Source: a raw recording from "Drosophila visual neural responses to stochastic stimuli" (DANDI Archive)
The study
The authors altered ion channel expression in single cell types of the fly motion-detection circuit and asked how input timing affects the speed tuning of direction-selective T4 (light-edge) and T5 (dark-edge) cells. Tm3 is an excitatory input to T4.

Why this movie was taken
It is one of many recordings across manipulations and controls, not chosen for what it shows. A living female fly with RNAi against the potassium channel slowpoke in Tm3; two-photon imaging (930 nm) of the optic lobe, with GCaMP6f in T4 and T5 (brighter when calcium rises). Left: fluorescence, fixed contrast. Right: dF/F against each pixel's 25th percentile in this clip, -54% (black) to +405.6% (white), dim pixels damped. Clip 0-59.69 s, 195 frames, about 0.31 s apart, each averaging 4 raw frames (raw 1-780 of 12762), so faster changes are blurred. Times assume 13 Hz (series header says 3 Hz, taken as an error). Visual stimuli were used, but what was shown, and when, is not stored. Scale not recorded; view may be rotated or mirrored. Apparently already motion-corrected: black margins and jumps can be artefacts, and stripes or uniform flicker are probably stray stimulus light. No structures are labelled.

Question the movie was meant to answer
Where and when, if at all, does T4/T5 calcium change during the session in this genotype?

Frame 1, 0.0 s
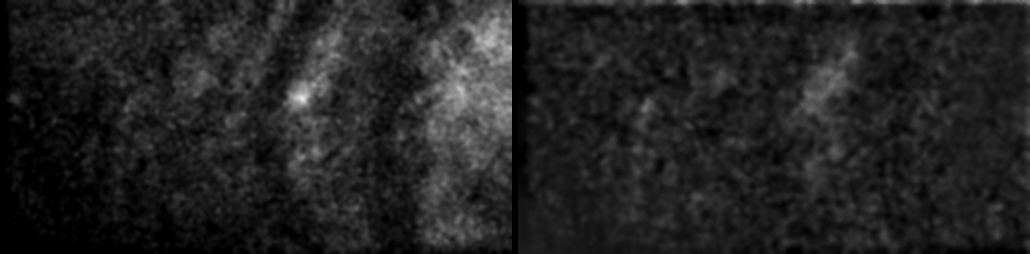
T4 and T5 are the fly's first direction-selective neurons. T4 dendrites in the medulla compare inputs arriving with different delays from neighbouring points in space, among them excitatory Tm3, to detect moving light edges. T5 does the same for dark edges in the lobula, using other inputs. Both send axons to the lobula plate, where four stacked layers each carry one preferred direction. Slowpoke is a calcium-activated potassium channel that helps repolarise neurons, so knocking it down in Tm3 could alter the timing or size of the signal T4 receives, and with it T4's speed tuning. T5 would be affected only indirectly, if at all.

GCaMP6f here reports calcium in T4 and T5, not in Tm3 itself. The labelled processes form an oblique central strip with one bright spot, fainter patches to one side, and a broad bright zone across a dark gap. The strips are probably lobula plate layers filled with T4/T5 terminals, but nothing is labelled to confirm that.

Most of the tissue sits near baseline. Calcium is modestly raised along the upper central strip, and perhaps weakly in a patch farther away. The broad zone is bright yet flat in dF/F, so it holds much indicator signal without a clear rise. Whether a stimulus is driving the strip is unknown.

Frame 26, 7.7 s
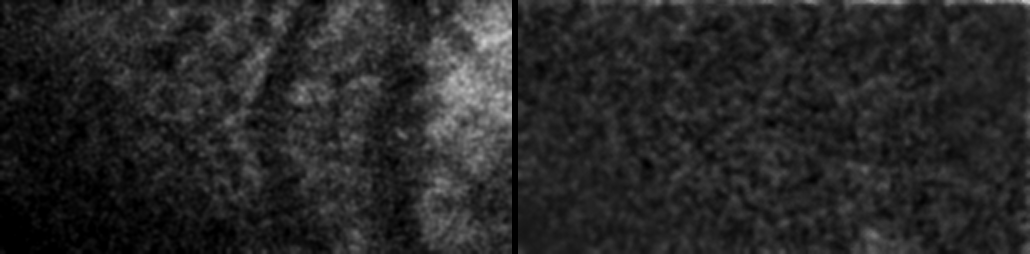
The T4/T5 processes settle to baseline. The raised calcium in the upper central strip is gone within the first second, fast enough for GCaMP6f once calcium entry stops and pumps and buffers clear it, although the first frame has a wider margin, so a tissue shift could have contributed. Small rises appear elsewhere: a lower patch of the same strip from 0.6 s to about 1.8 s, and a small arc on its side toward the broad zone that lasts through 2.5 s and is nearly gone by 3.7 s. If real, these are probably small groups of terminals active separately, since retinotopic neurites can respond locally, but spontaneous activity fits equally well.

From about 3.7 s the strips stay near baseline, with no layer-wide response. The former bright spot remains dimly visible yet flat in dF/F, suggesting dense indicator or steady resting calcium. A faint patch at the lower edge at 7.7 s needs confirmation. Silence could mean no stimulus or an ineffective one, so it says nothing yet about slowpoke loss in Tm3.

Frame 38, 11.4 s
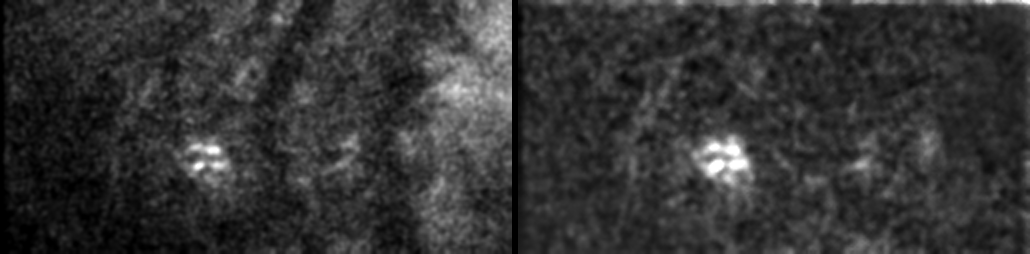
The T4/T5 arbor leaves its quiet state, and calcium now rises in separate compartments in turn. The lower-edge patch at 7.7 s was probably real: at 8.0 s neurites are active on both sides of the narrow oblique gap, and the strip beside the dark gap then dominates, peaks near 8.6 s and is quiet by about 10 s. Meanwhile a thin curved row of neurites lights up in the far corner and active arcs then appear further in. A focus across the narrow gap from the central strip becomes active at 9.2 s, peaks near 9.8 s and fades.

The largest rise enters the dim neuropil at the lower edge at 10.2 s and moves away from it, strengthening to a four-lobed cluster by 11.4 s. On both sides of the narrow gap activity thus starts near that edge and travels up, probably as neighbouring terminals are recruited in turn by a moving stimulus. The background outside the neurites also rises from about 8 s, probably stray light from a brightening screen, which favours a light edge and hence T4. The lobes could be separate terminals or one site smeared by motion within the four-frame average. An edge patch of the broad zone climbs steadily from 8 s. None of this can be attributed to slowpoke loss.

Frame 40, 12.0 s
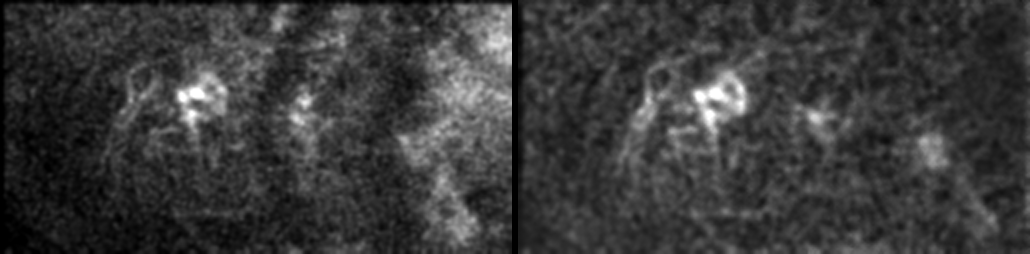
The T4/T5 activity moves on through the dim neuropil, with one site falling as the next rises. The four-lobed cluster loses most of its signal by 11.7 s, when a weaker column reaches away from the lower edge; by 12.0 s the strong calcium sits farther along that path, in a ring with branching neurites. The curved neurites beside it brighten in place, so a shift of the whole tissue cannot explain the advance, though focus changes may affect the shapes.

This continues the progression from 10.2 s and strengthens the idea of neighbouring arbors recruited in turn. The diffuse background, probably stray screen light, is still rising, so a moving light edge is likelier than a spontaneous wave. The ring could be looping terminals or a cell body with a dark nucleus.

In the central strip, an arc low down fades by 11.7 s, and a focus beside the bright spot becomes active at 12.0 s, so activity climbs on that side too. In the broad zone, the edge patch persists and a weaker band joins it, so some neurites there respond as well.

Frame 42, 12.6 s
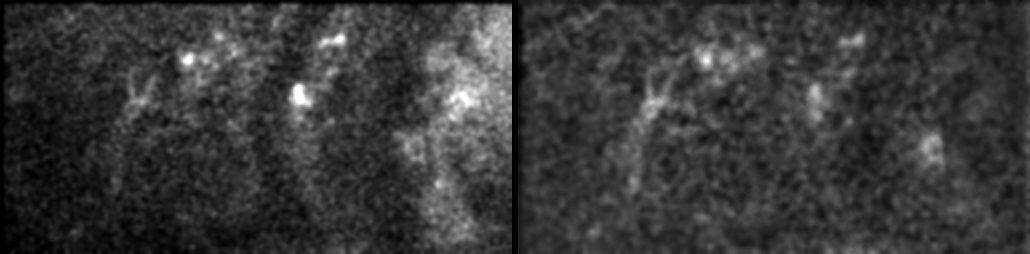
The T4/T5 wave of activity moves a little farther from the lower edge and then wanes. By 12.3 s the ring has been replaced by a compact spot and an oblique bar beyond it, and by 12.6 s only weak foci remain there. The curved neurites and the edge patch of the broad zone are strongest around 12.3 s, then decline without moving along, so calcium entry has probably slackened at several sites at once.

The ring's loss within one frame makes a cell body less likely than looping terminals, since somatic calcium usually clears more slowly. It is also fast for GCaMP6f decay alone, so a change of focal depth may contribute. In the central strip, the bright spot more than doubles at 12.3 s and has begun to fall by 12.6 s, so its brightness now is mostly a calcium response rather than resting signal. A small focus higher in the strip replaces a faint loop, suggesting activity has reached terminals there. The diffuse background is near its maximum, as if the screen had finished brightening, which fits a light edge that has nearly completed its sweep.

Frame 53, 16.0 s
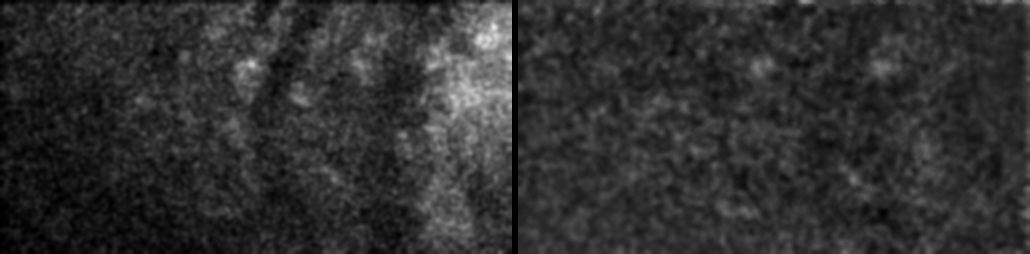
The T4/T5 processes return to near baseline as the burst ends, over about two seconds and at staggered times. The branched neurites still carry raised calcium at 13.8 and 14.2 s but are flat by 14.8 s. The edge patch of the broad zone outlasts them, fading through 14.8 s and nearly gone by 15.4 s. Probably calcium entry stopped and pumps cleared the remainder, with GCaMP6f unbinding adding to the lag. The thin row in the far corner brightens again at 13.2 to 13.8 s, then fades, so one or more neurites there may have responded a second time.

The branched neurites and the bright central-strip spot dim together at 13.2 s and recover together at 13.8 s. Such distant structures are more likely sharing a focus shift than pulsing in step, so some of the earlier stepwise advance may also reflect changing depth. Only weak foci remain at 16.0 s, one in the central strip and one across the narrow gap. The diffuse background stays raised, so the screen has probably stopped changing but remains bright, and a steady bright field no longer drives these motion detectors.

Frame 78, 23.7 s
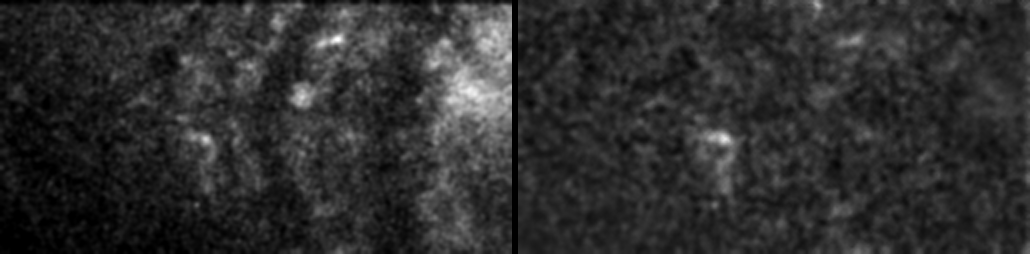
The T4/T5 arbor falls quiet by about 16.5 s, then responds at a few scattered sites rather than in another wide burst. The central-strip spot rises and fades between 17.2 and 18.8 s, then fills two adjoining lobes from 19.7 s, peaking at 20.6 s, when short neurites farther up the strip and across the narrow oblique gap are also active. At 21.2 s a thin process ending in a bright swelling gives the strongest signal, then weakens by 22.5 s as the lobes fade. The spot clearly responds, so its brightness is not only steady resting signal.

At 23.1 s a cluster becomes active low in the dim neuropil, about where the four-lobed cluster stood at 11.4 s, strengthens at 23.4 s and by 23.7 s is a hooked neurite slightly farther from the lower edge. Its compact shape suggests one or a few terminals with their stalk.

The diffuse background falls in steps from about 20.5 s, as if the screen were darkening, so these responses probably follow a dark edge and may belong mainly to T5. The early foci form no clear sweep. The broad zone shows only small patchy rises.

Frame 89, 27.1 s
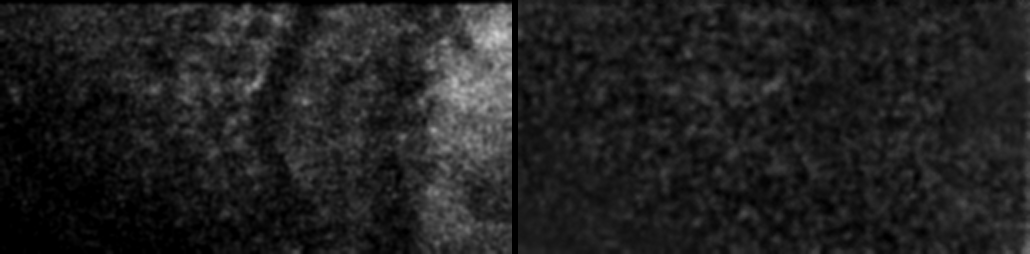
The T4/T5 activity advances through the dim neuropil and then the arbor returns to baseline. The hooked neurite's place is taken at 24.0 s by neurites farther from the lower edge, and at 24.3 s by looped neurites still farther up, with weaker patches on both sides of the narrow gap. This follows much the same path, in the same sense, as the advance from 11.4 to 12.3 s, so neighbouring terminals are probably recruited in turn again.

Other sites are less ordered. One focus low in the central strip, beside that gap, outlasts the rest: it is clearest near 24.6 to 24.9 s and fades through 25.8 s, a gradual decline that fits calcium clearance. A separate patch higher in the strip is raised at 25.5 to 25.8 s, then a faint row of neurites across the gap at 26.5 s, almost gone by 27.1 s.

The diffuse background finishes falling by about 25 s, so the round probably accompanies a dark edge and the silence its end. The hook's abrupt replacement and the central-strip spot's loss from view by 27.1 s suggest changing depth as well. The broad zone shows only weak patches.

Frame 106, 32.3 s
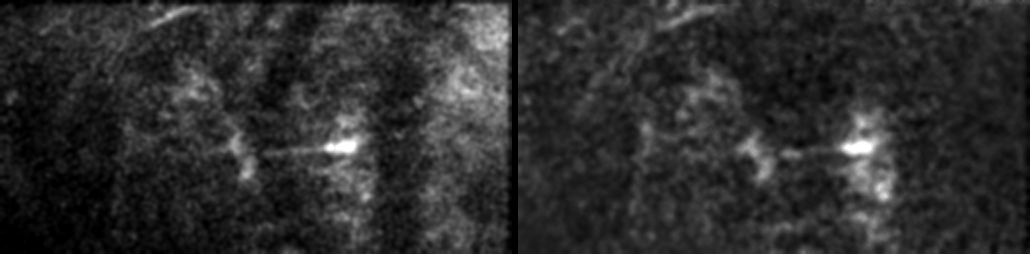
The T4/T5 arbor stays near baseline for over four seconds, then becomes active in several compartments in quick succession. Until 31.4 s only two small foci in the dim neuropil come and go at the same sites, as slight depth changes could produce. At 31.7 s the lower part of the strip beside the dark gap and the far-corner row begin to rise; at 32.0 s a swelling in the strip is strongly active, and by 32.3 s short neurites across the narrow oblique gap and patches farther up have joined.

A thin active process joins the brightest swelling to the neurites across the narrow gap. It is probably an axon crossing from one layer to another, with the swelling a terminal or varicosity.

The same strip, swelling and far-corner row were active together at 8.3 to 8.9 s, about 24 s earlier. The diffuse background starts to rise again from about 32 s, as it did from 8 s, so a recurring brightening stimulus probably drives both. The broad zone has risen by less than a tenth beyond this background, so the strip's calcium rise is selective rather than stray light across the field.

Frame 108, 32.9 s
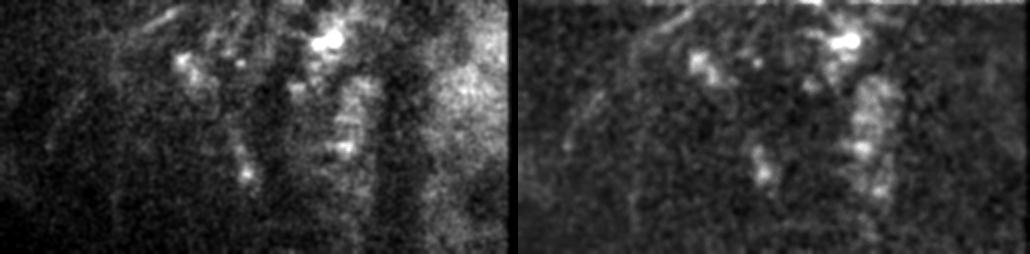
The T4/T5 activity advances up the central strip, away from the lower edge. By 32.6 s calcium falls near that edge as it rises just above the bright swelling, and a weak focus appears in the upper strip. By 32.9 s this focus is a strong two-lobed signal with smaller sites below it, while the swelling has dimmed. The swelling stays in place, so sideways drift does not explain the advance. The thin axon-like process fades by 32.6 s, from calcium clearance or a slight depth change.

Across the narrow gap, a patch farther up strengthens and the lower neurites shrink to one focus. An outer neurite in the far corner peaks at 32.6 s, then weakens.

The order resembles the advance of 8.0 to 9.8 s, which also began beside the dark gap and ended far from the lower edge. Successive recruitment of retinotopic terminals by a repeated moving light edge is therefore more plausible. The broad zone now rises too, by about a quarter since 31 s after allowing for stray light, most in its central part, so some processes there probably respond, though a focus shift could add to it.

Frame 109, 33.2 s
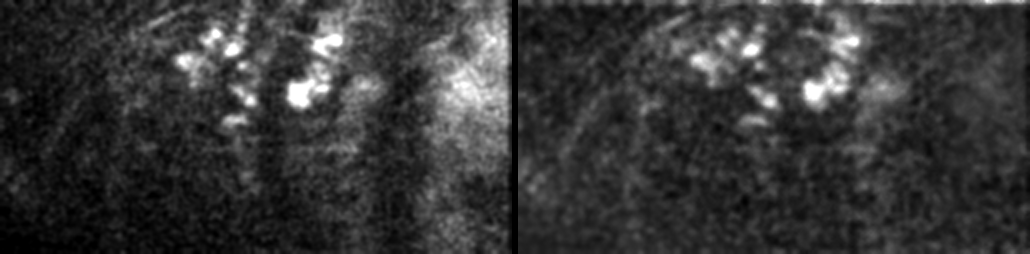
The T4/T5 activity concentrates farther from the lower edge on both sides of the narrow gap, as lower sites lose signal. In the central strip, the neurites beside the dark gap fall to a faint trace, while a weak site at 32.9 s becomes the strongest, joined to a looped cluster that probably represents neighbouring terminals. Across the gap, the lower focus disappears as several short neurites and foci higher up become active. The two-lobed upper focus and the outer patch stay in place, so sideways drift cannot explain this.

The advance is not strictly ordered, because the new strongest site lies slightly nearer the lower edge than the two-lobed focus already active. Terminals with different delays, perhaps of different subtypes, could share one moving stimulus. Several neurites vanish within one frame, near the limit for GCaMP6f decay, so changing depth probably contributes. The broad zone is now about a third above its level at 31 s after allowing for stray light, a diffuse rise that its dense resting signal makes hard to see in dF/F.

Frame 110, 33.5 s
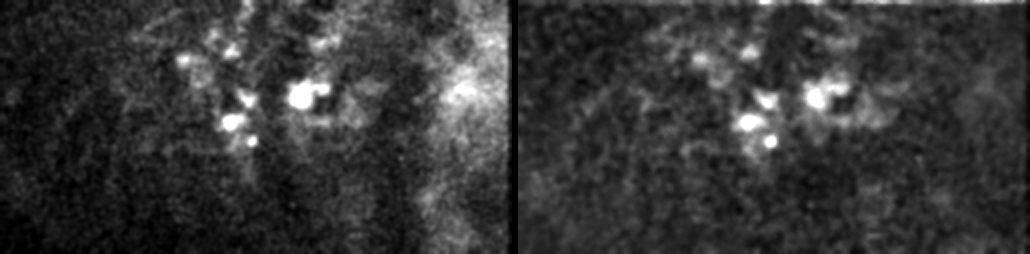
The T4/T5 activity stops advancing and shifts partly back toward the lower edge. Across the narrow gap, calcium rises strongly in a neurite that was only a weak arc at 33.2 s, and a compact new focus appears below it, while the foci higher up weaken. In the central strip, the two-lobed upper focus loses most of its signal. The strongest site there stays active in place, with its looped neighbours reduced to a short arm, so sideways drift of the whole tissue cannot explain the redistribution.

This weakens my reading of one steady sweep away from the lower edge. Terminals on the two sides of the gap could belong to layers with different preferred directions or delays, or the stimulus may not be a single moving edge. Because the upper sites dim as the lower ones brighten, a tilt or depth change may also contribute. The broad zone stays diffusely raised, with no focal site that follows the shift, so the redistribution is local to the strips.

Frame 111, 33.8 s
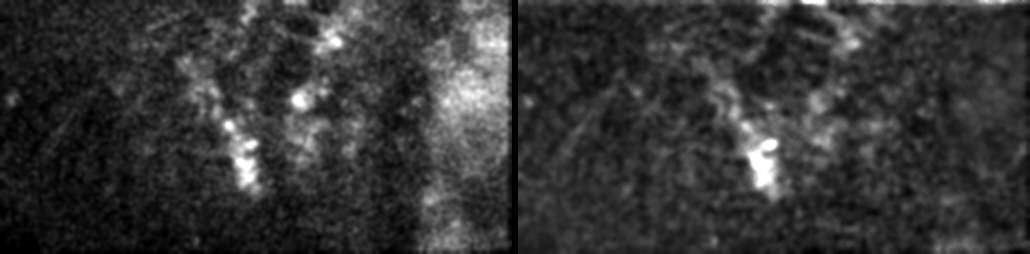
The T4/T5 activity on the far side of the narrow gap moves on toward the lower edge, while the central strip weakens. The compact focus there at 33.5 s stays in place. Directly below it, neurites that were only faintly active now form a strong, elongated cluster, probably several neighbouring terminals, and the two neurites above it lose most of their signal. The fixed focus argues against sideways drift of the whole tissue.

With the step at 33.5 s, this makes a short, ordered return on this side, opposite to the earlier advance. A stimulus that reversed or was followed by another could recruit terminals this way, but so could spontaneous activity or a tilting focal plane.

The strongest central-strip site loses its arm and most of its dF/F yet remains visible, so much of what is left is probably resting signal. That drop within one frame is fast for GCaMP6f, so depth change probably contributes. The strip is not silent, however: weaker neurites stay active at its upper end and a loop below the spot begins to rise, so this side may be turning back as well. The broad zone remains diffusely raised.

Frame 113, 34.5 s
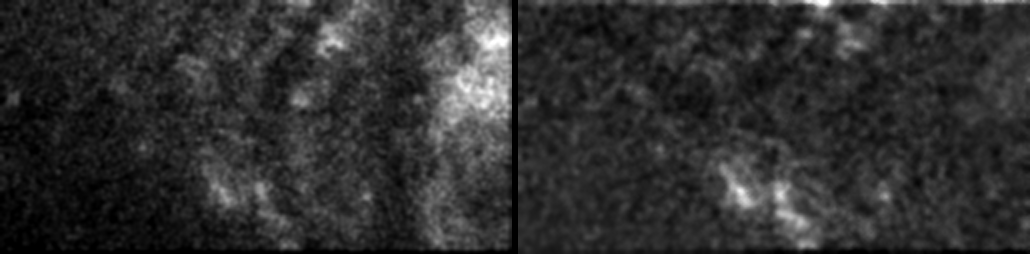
The T4/T5 activity on the far side of the narrow gap nears the lower edge and weakens. By 34.2 s the strong cluster has lost its upper part, and calcium is highest at its lower end with a weaker focus below. By 34.5 s an oblique neurite reaches nearly to the edge, while another becomes active on the outer side, so recruitment also spreads sideways. These are probably neighbouring terminals.

In the central strip, a patch well below the bright spot becomes active at 34.2 s and shrinks to a small focus by 34.5 s. Activity is therefore moving toward the lower edge on both sides of the gap at similar times, which supports a reversed or second stimulus passing the retinotopic map, though a spontaneous wave remains possible. The spot holds its position, arguing against sideways drift, but keeps dimming, so its brightness at 33.8 s was not all resting signal unless depth changed. The broad zone is still diffusely raised.

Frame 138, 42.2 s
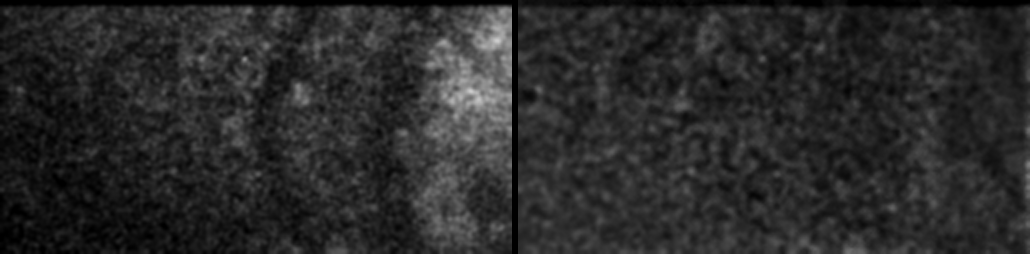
The T4/T5 arbor ends its run toward the lower edge, fires one more brief burst, and then goes quiet. Two foci close to that edge are still strong at 34.8 s, faint at 35.1 s and gone by 35.4 s, so calcium entry stopped abruptly and clearance took only about half a second, plausible for GCaMP6f.

At 36.0 to 36.6 s the upper central strip, the bright spot, the long curved neurites of the dim neuropil and patches of the broad zone, including its edge patch, brighten together, strongest at 36.3 s. This is probably a real response, because the spot, the curved neurites and the edge patch were also active together from 12.3 to 13.8 s, likewise near the end of a rise in the diffuse background. A change of depth may add to it, since the spot is out of view at 35.7 s.

A thin row near the lower edge is faintly raised at 36.9 s, and the spot and one focus across the narrow gap rise slightly near 39 s. Otherwise the arbor is near baseline from about 38 s, while the background stays raised, as under a screen that is bright but no longer changing. Without a control this says nothing about slowpoke loss in Tm3.

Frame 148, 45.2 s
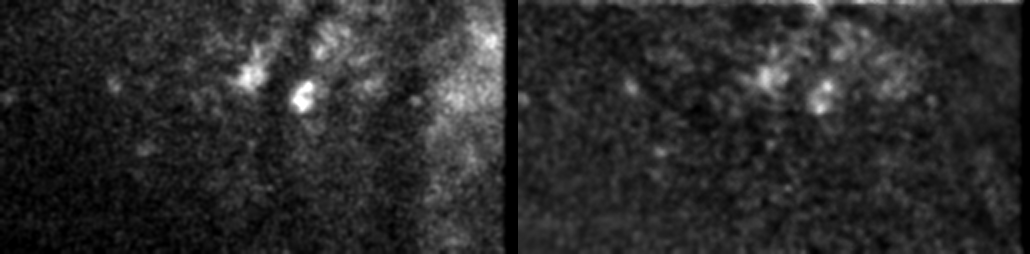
The T4/T5 arbor leaves its quiet state with a local burst centred on the upper central strip. After staying flat through 43.1 s, the bright spot and a short neurite above it become active together by 43.7 s. The spot stays active in place, so it clearly carries responsive neurites as well as resting signal. The upper site narrows to a focus at 44.3 s, then becomes a strong lobed cluster with a thin side process at 44.6 s, probably neighbouring terminals with an axon branch.

By 45.2 s this cluster has broken into weaker patches while calcium rises strongly across the narrow gap. Two small foci in the dim neuropil also appear as the field shifts; they sit where the foci near 31 s did, so movement may bring them into view.

Unlike the burst at 32.3 s, this one does not begin near the lower edge. It instead repeats the round that began at 19.7 s, with the same spot, short neurite and side process active first, about 24 s later. The diffuse background again starts to fall, so a recurring darkening stimulus probably drives both, perhaps mainly through T5. The broad zone rises only slightly.

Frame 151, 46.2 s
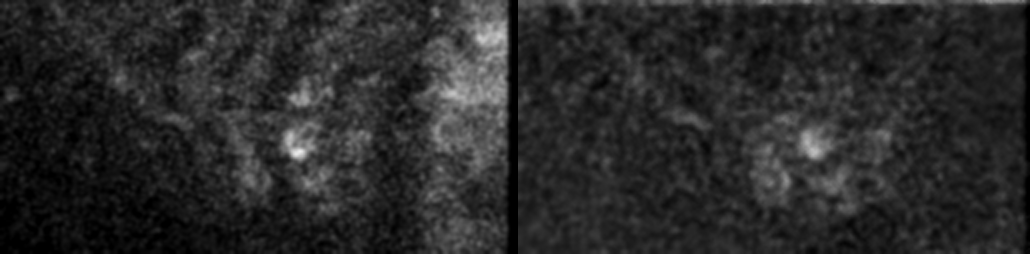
The T4/T5 activity moves toward the lower edge on both sides of the narrow gap. In the central strip, neurites below the bright spot begin to rise at 45.5 s, form a faint loop at 45.8 s and become the strongest site by 46.2 s, with weaker patches beyond. The spot stays in place as its dF/F fades, so the tissue has not simply slid sideways. Across the gap, the strong cluster breaks up by 45.8 s while a dim column rises lower down, leaving a small ring-like patch by 46.2 s, probably several terminals. A thin neurite farther out also becomes faintly active.

This parallel progression resembles the return at 33.5 to 34.5 s, so the present burst may be the opposite-direction counterpart of the 32.3 s advance rather than something unrelated. A moving stimulus crossing the retinotopic map would explain it, though a spontaneous wave or tilting focal plane could too. The broad zone remains flat in dF/F.

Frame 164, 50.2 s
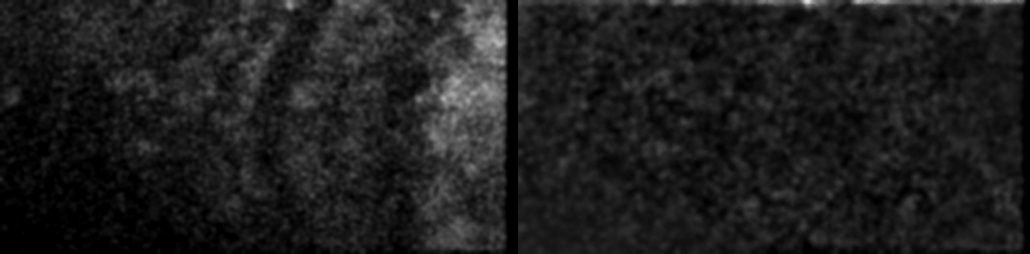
The T4/T5 activity completes its run to the lower edge and then dies away, leaving the arbor at baseline by 49.5 s. In the central strip, the loop below the bright spot drops sharply by 46.8 s as two or three foci nearer the edge become active. By 47.4 s these are quiet and only weak patches remain at the edge itself, while the ring-like patch across the narrow gap is already gone. The loop stays in place, so recruitment of successive terminals explains this better than sideways drift. It strengthens the idea that this burst runs opposite to the 32.3 s advance.

The loop then holds roughly half of its peak rise until about 48.3 s and falls to baseline by 49.5 s, and the spot stays slightly raised until about 48 s. Such a plateau is longer than simple GCaMP6f decay. The diffuse background keeps falling until about 48.5 s, so the screen is probably still darkening and weak continuing input best explains it, though slow clearance is possible. Without a control, it cannot be credited to slowpoke loss in Tm3. The broad zone remains nearly flat.

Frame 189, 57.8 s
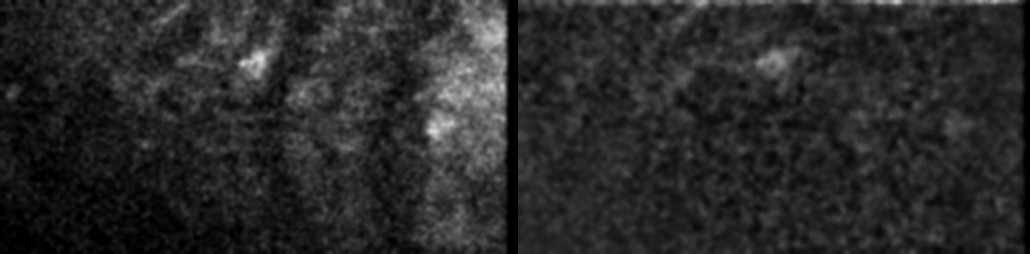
The T4/T5 arbor stays at baseline until about 55.4 s, then becomes active again in an ordered way. At 56.3 s a thin process crossing the dim neuropil, with short side branches, lights up as the strip beside the dark gap begins to rise. By 56.6 s calcium is raised in a short chain of foci in that strip, strongest at 56.9 s, probably neighbouring terminals. Across the narrow gap, farther from the lower edge, a compact site is already active at 56.9 s and becomes a lobed cluster by 57.8 s, when the chain is quiet. A patch inside the broad zone also brightens in place but shows little dF/F, as expected where resting signal is already high.

The tissue stays in register, so sideways drift cannot explain the switch, although depth change may contribute. The strip followed by the site across the gap repeats the order of 8.3 to 9.8 s.

Bouts have begun near 8, 19, 32, 43.5 and 56 s, roughly 11 to 13 s apart. The diffuse background rises with the first, third and fifth and falls with the second and fourth, so the screen probably brightens and darkens in turn. A repeated stimulus therefore explains the spacing much better than a spontaneous rhythm.

